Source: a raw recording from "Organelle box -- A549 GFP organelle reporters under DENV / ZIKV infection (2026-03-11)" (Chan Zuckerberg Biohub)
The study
Live A549 human lung adenocarcinoma cells, each well carrying one GFP-tagged organelle marker, were filmed uninfected (two wells) or after dengue or Zika virus was added, to record organelles and cell shape over time.

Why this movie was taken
It is one field of nine from dengue well C2 with the LAMP1 marker; Zika (D2) and uninfected (A2, B2) fields share its layout and fixed contrast. Nobody chose it for what it shows, and it may be uneventful. Left: GFP-LAMP1, a lysosome marker, as the archive's maximum projection, which may not span the cells' whole depth; gamma 0.7, reduced in size, and the brightest parts can saturate. Right: one plane of label-free phase, reconstructed from brightfield. Spinning-disk confocal, 0.353 µm per pixel. Only 4 frames, at 0, 6, 12 and 18 h after the first; filming began a few hours after virus was added, exact delay and dose not given. No channel shows which cells are infected. Cells can move, divide or detach unseen between frames. Bleaching, drift and focus are uncorrected. Fields of one well may overlap and are not independent replicates.

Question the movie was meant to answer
Do the distribution and brightness of LAMP1 signal, and the shape, number and attachment of cells, change over 18 h in a dengue-exposed well, and does any change differ from uninfected or Zika wells?

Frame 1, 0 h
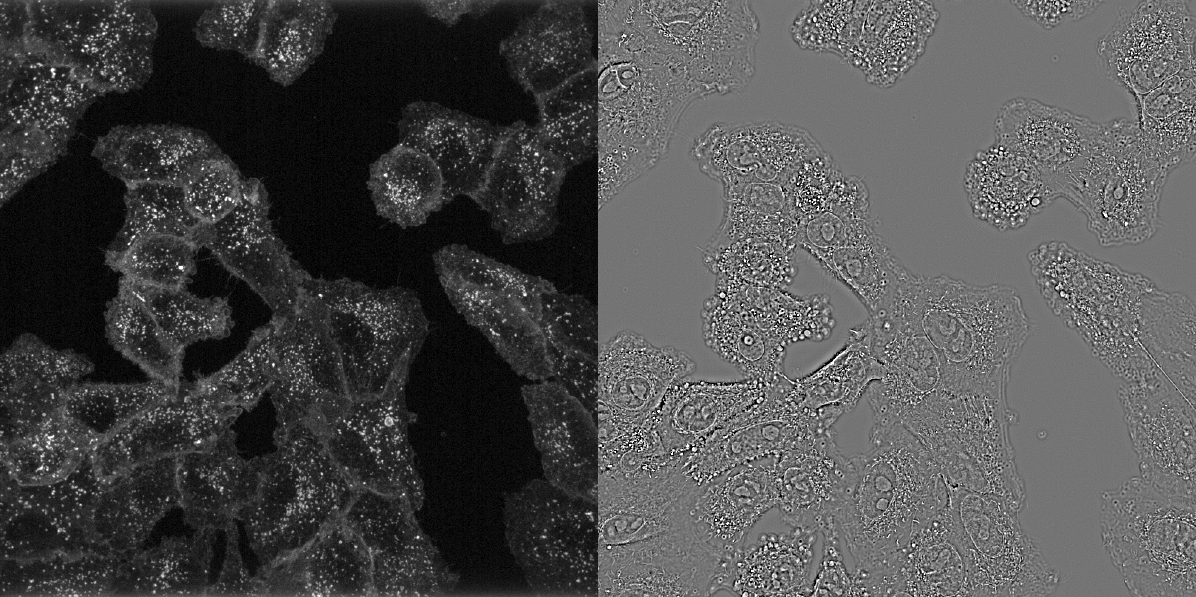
These A549 cells are adherent lung epithelial cells, growing here as islands joined edge to edge, with bare substrate between them. GFP-LAMP1 marks their degradative compartment: LAMP1 is a heavily glycosylated membrane protein that reaches lysosomes and late endosomes from the Golgi, partly by way of the cell surface. Each cell accordingly carries dozens of separate bright puncta, often clustered to one side of a darker nuclear area, plus a weaker signal outlining cell borders and fine protrusions. That outline probably reflects a plasma-membrane pool, perhaps enlarged by expression of the tagged protein.

In other work, dengue enters by endocytosis, fuses from acidifying endosomes and replicates on remodelled ER, while altering autophagy and lipid use. The experiment asks whether lysosome position or abundance, and cell attachment, change as infection might progress.

At this point, already hours after virus addition, most cells are spread, with thin margins and visible nuclei and nucleoli in phase. A few are compact and domed, including one at the edge of a small group; they could be preparing to divide, recently divided, poorly attached or stressed. They keep discrete puncta, and no widespread detachment is evident. Nothing here identifies infected cells, so this is a starting reference, not a pre-infection baseline.

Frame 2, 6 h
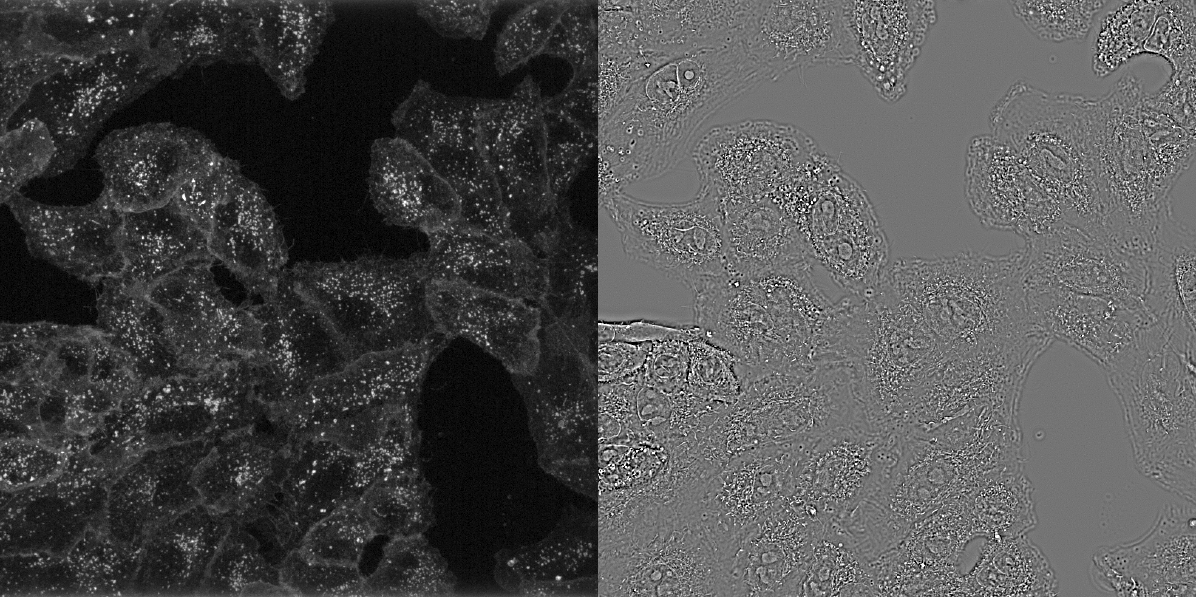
The cells have spread and closed ranks rather than letting go of the substrate. The central island and its right-hand neighbours are now joined by a bridge of flattened cells, and the gap inside the central island has shrunk to a slit crossed by fine protrusions. Probably actin-driven lamellipodia and new cell-cell contacts did this, with division or cells entering from outside the field possibly contributing; six hours between frames hides the steps.

Most of the domed cells seen earlier now have flatter counterparts, which favours incomplete spreading or recent division over irreversible injury, although identities are uncertain. One group at the left margin looks thicker and sharply edged in phase, perhaps from crowding or overlap.

LAMP1 remains in discrete puncta beside dark nuclei, with some tighter or coarser clusters. These could reflect juxtanuclear transport, fusion or simply overlapping lysosomes in projection. There is no field-wide brightening or dispersal, and nothing here is attributable to dengue without the comparison wells.

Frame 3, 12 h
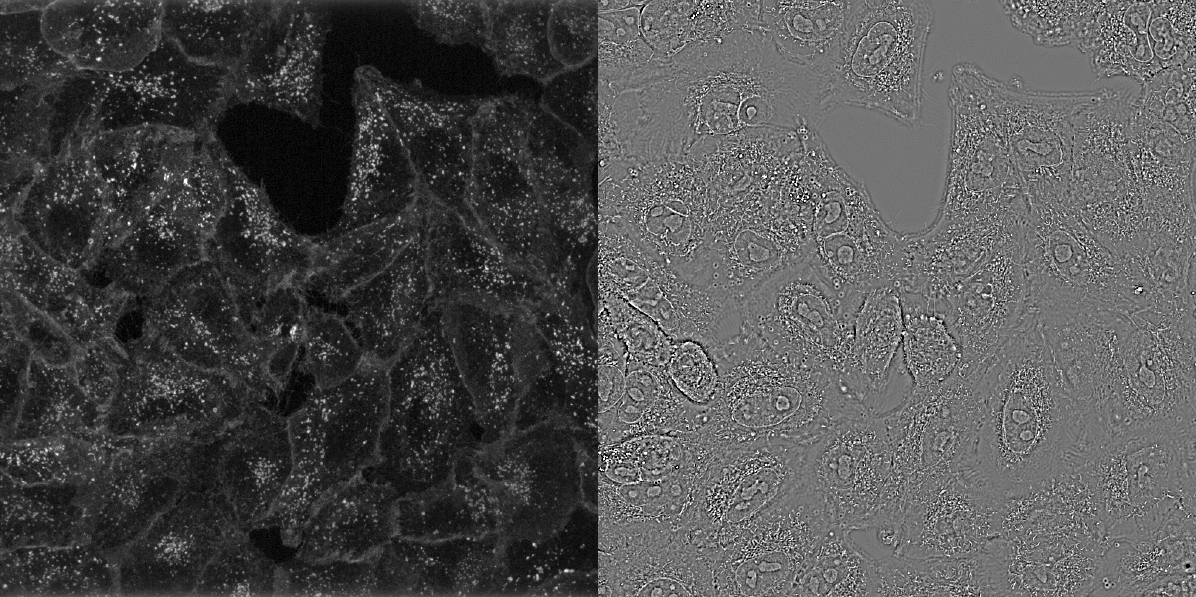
The A549 cells have turned separate islands into a nearly continuous sheet: the large lower-right space has filled, and the upper one is now a smaller pocket. Spreading and migration probably did most of this, with division adding cells. The smooth, inward-curving margins around the pocket suggest cells under tension, perhaps from actin cables linked across neighbours, though actin is unlabelled.

Near the centre, two compact cells face each other across a sharp cleft where flat cells lay before. Neither shows the clear nucleoli of its neighbours. They are probably recent daughters still respreading, although mitosis was not seen and retraction or stress is possible. One carries a tight, bright LAMP1 cluster beside the cleft. Small gaps crossed by fine fibres remain around them and elsewhere, and a few thick cells persist at the left margin.

LAMP1 remains mostly punctate. Some clusters are juxtanuclear; in at least three cells bordering the pocket they lie between nucleus and free edge, perhaps reflecting polarity. One of these, apparently binucleate, already held its puncta on that side at 6 h, so the arrangement can last for hours. The puncta look slightly dimmer overall, which flattening, bleaching or focus could explain. Continued attachment and closure argue against widespread cell damage, but do not exclude infection.

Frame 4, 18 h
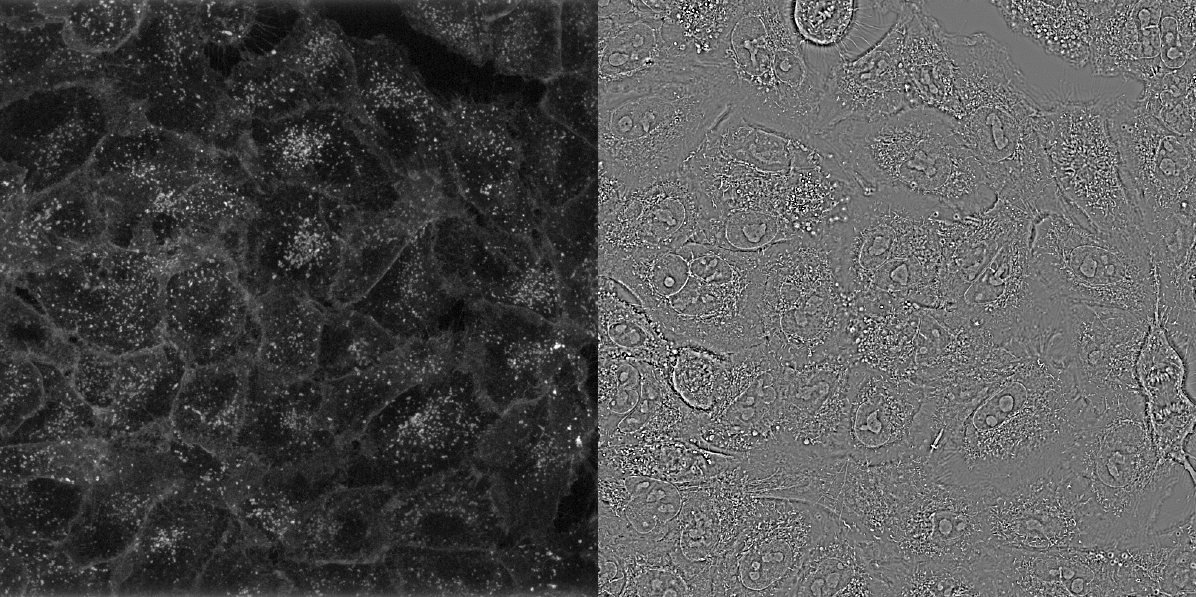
A549 cells are dividing as the sheet closes. At the right margin a narrowed, thick-edged cell is in anaphase: two toothed plates of condensed chromosomes lie about 13 µm apart along its length. The gap beside it and the thin tether at its tip therefore probably come from mitotic retraction, not injury. A second cell, at the upper edge, has rounded around a bar of condensed chromosomes, which suggests prometaphase or metaphase, and fine retraction fibres still tie it to its surroundings. In other cells such fibres hold a dividing cell to the substrate and guide its daughters as they respread [PMC7614879]. The compact central pair has been replaced by flatter cells, which fits that sequence but does not prove it.

The anaphase cell carries the sharpest LAMP1 clumps in the field, mostly between each chromosome set and the nearer end of the cell, and the rounded cell also has an elongated bright clump. Lysosomes may gather into fewer, larger groups during division, or simply stack in thick cells.

Cells now lie across the upper pocket, leaving open substrate mainly along the upper right. Two near it hold dense LAMP1 clusters. One is probably the binucleate cell that bordered the pocket: its cluster is rounder but still on the side of the nuclei that faced the opening, so losing the edge did not visibly reverse its polarity. Neighbours keep scattered puncta, with no field-wide collapse or brightening. Coarse granules crowd some cells in phase, possibly lipid droplets or vacuoles. None of this can be assigned to dengue.

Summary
A549 cells advance over bare substrate by pushing out thin, probably actin-driven margins, and here they filled the space between neighbours. Over 18 h these cells went from separate islands (0 h) to bridged groups (6 h), then to a nearly continuous sheet around one concave pocket (12 h). By 18 h cells lay across that pocket, and cover had risen from about 68% to 98% of the field. Spreading and migration probably did most of this. Division also contributed: at 18 h one cell is in anaphase and another has rounded around condensed chromosomes, and nuclei counted by eye rise from roughly 40 to 50.

LAMP1-positive late endosomes and lysosomes, which motors carry along microtubules, stayed as discrete puncta throughout, beside a weak cell-border pool. Their layout varied between cells: scattered in many, lying toward the free edge in at least three cells at the pocket (12 h), and densely clustered in two cells near the closed pocket (18 h). Typical puncta dimmed by about a fifth. The sharpest clumps at 18 h lie in the anaphase cell.

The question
Partly. In this field cells flattened, increased in number and stayed attached; the rounding and narrowing at 18 h belong to division, so they are not evidence of weakening attachment. LAMP1 did not collapse, disperse or brighten, and the clustering of puncta across the field stayed steady.

Comparison with another dengue field, two Zika fields and two uninfected fields shows nothing specific to dengue. Cell cover rose in all of them: from 57 to 87% in the other dengue field, by 9 to 14 points with Zika and by about 20 points uninfected. Typical puncta also dimmed everywhere, by about 18 to 32%, so bleaching or another shared cause is likelier than infection. Starting density differed, the uninfected fields being sparser, and these few fields from single wells cannot exclude a small effect. Without an infection marker, survival does not show that infection failed.

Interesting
1. Lysosome position may follow contact with open substrate. An apparently binucleate cell kept its LAMP1 puncta on the side of its nuclei facing the opening from 0 to 12 h, and probably the same cell kept them there, in a rounder cluster, after closure. Its polarity may thus outlast the edge. Confidence is low, because identity rests on paired nuclei at 6 h intervals. Testing needs tracking every 10 min with a centrosome marker in uninfected wells.

2. Dividing cells carry coarse, bright LAMP1 clumps. The anaphase cell at 18 h holds the sharpest, and one of the two compact cells at 12 h, probably daughters, had a tight cluster. Rounded or narrowed cells with retraction fibres and bright puncta also occur in Zika and uninfected fields. I am confident of the anaphase, but not whether lysosomes coalesce or merely stack in thicker cells. Z-stacks with a DNA dye would tell.

3. Coarse phase granules crowd some cells at 18 h, but compact cells already had them at 0 h, and cells in uninfected and Zika fields have them too, which weakens any link to infection. They could be lipid droplets, vacuoles or, given A549's alveolar type II-like origin, lamellar bodies. Identity is uncertain; neutral-lipid dye and ABCA3 staining, scored against infection, would test it.

